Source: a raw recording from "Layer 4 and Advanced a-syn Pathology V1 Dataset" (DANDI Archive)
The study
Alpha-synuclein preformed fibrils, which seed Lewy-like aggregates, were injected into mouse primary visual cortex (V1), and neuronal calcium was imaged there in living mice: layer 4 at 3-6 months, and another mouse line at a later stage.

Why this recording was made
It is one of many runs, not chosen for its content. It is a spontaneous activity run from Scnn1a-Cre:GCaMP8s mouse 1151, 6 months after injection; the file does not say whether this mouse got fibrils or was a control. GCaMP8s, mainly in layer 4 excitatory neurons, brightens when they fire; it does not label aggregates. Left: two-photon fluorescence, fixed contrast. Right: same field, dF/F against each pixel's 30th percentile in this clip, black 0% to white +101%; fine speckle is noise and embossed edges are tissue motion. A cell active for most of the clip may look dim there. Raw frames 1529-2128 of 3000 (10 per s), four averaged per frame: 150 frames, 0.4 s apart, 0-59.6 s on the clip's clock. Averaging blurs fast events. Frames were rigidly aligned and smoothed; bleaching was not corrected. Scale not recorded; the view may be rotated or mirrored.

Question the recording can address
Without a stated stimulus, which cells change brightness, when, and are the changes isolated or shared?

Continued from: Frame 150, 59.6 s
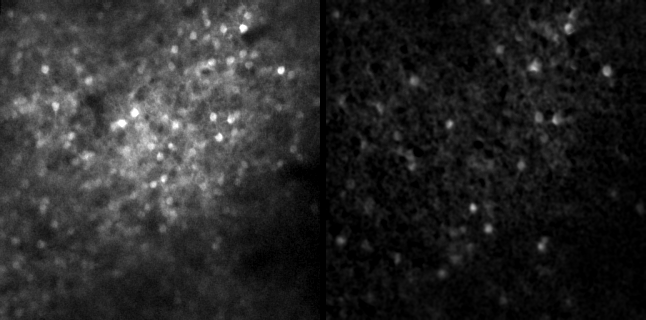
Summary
In mouse visual cortex, layer 4 excitatory neurons combine thalamic and local input. When they spike, calcium enters and GCaMP8s brightens; pooled signal from dendrites and axons gives the neuropil glow. Here, activity passed among changing small sets of cells. After a weak shared rise at 0.8 s, bouts became staggered. A left-edge cluster peaked near 13 s, then a central neuron burst at 14.0 s, peaked again near 17.6 s and fired once more, briefly, at 31.2 s. Three scattered cells deepened their bouts together near 22 s, and an upper-right pair began a sustained bout around 24 s. Three left-edge neurons began within about a second near 40 s, but ended separately. Other cells started long bouts from 41 to 46 s, two of them together near 42 s. The patch quieted near 8, 15–16, 34–37 and 53–56 s, before another group brightened at 58.4–59.6 s. The neuropil swung between about 9% below and 20% above its baseline, while many bouts continued through its swings.

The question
The movie answers this partly. Brightness changes are mostly cell by cell, with loose local sharing: after subtracting local neuropil, correlation between cells averages 0.20 for those within about three soma widths and 0.04 for the most distant. Isolated bursts are clearest in the central neuron at 14.0 and 31.2 s. Neighbours often differ, as in the central pair at 1.6 s. Sharing is most credible in the left-edge cluster (12–13 s), the upper-right pair (24–26.8 s) and the left-edge trio (39.6–40.4 s), when more onsets coincide across the patch than independent cells would be expected to give. Broad neuropil rises at 38.0, 46.4, 50.8 and 59.6 s are more likely neural than optical, because displacement hardly predicts them and the tissue texture stays in focus; an overall brightness change is not excluded. Only around 6 s does the field clearly blur. No cause, spike count or effect of aggregates can be established.

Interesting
First, neighbouring neurons start together but stop separately, as in the left-edge trio after 40 s. Shared input might recruit cells whose duration depends on intrinsic properties or inhibition. I am moderately sure of the pattern, not its cause; longer motion-corrected recordings with electrophysiology and manipulation of inhibitory cells could test it.

Second, most somata that look dark when the neuropil brightens have not fallen; they hold their level while the glow around them rises. Some are pauses in cells with a raised baseline: the far-left cell is bright in raw fluorescence at 0.0 s but below baseline at 33.6 s. Confidence is moderate to high; a calcium-insensitive structural marker would confirm it.

Third, neuropil swings do not follow tissue displacement here, or in a second run of this mouse and one of another mouse. In layer 2/3 of mouse V1, neuropil activity is highly coherent over at least 200 µm and much more so than activity between cells, and depends on brain state [PMC5519560]. The swings might therefore reflect shared input or arousal; I am unsure, and simultaneous pupil and running measurements could tell.

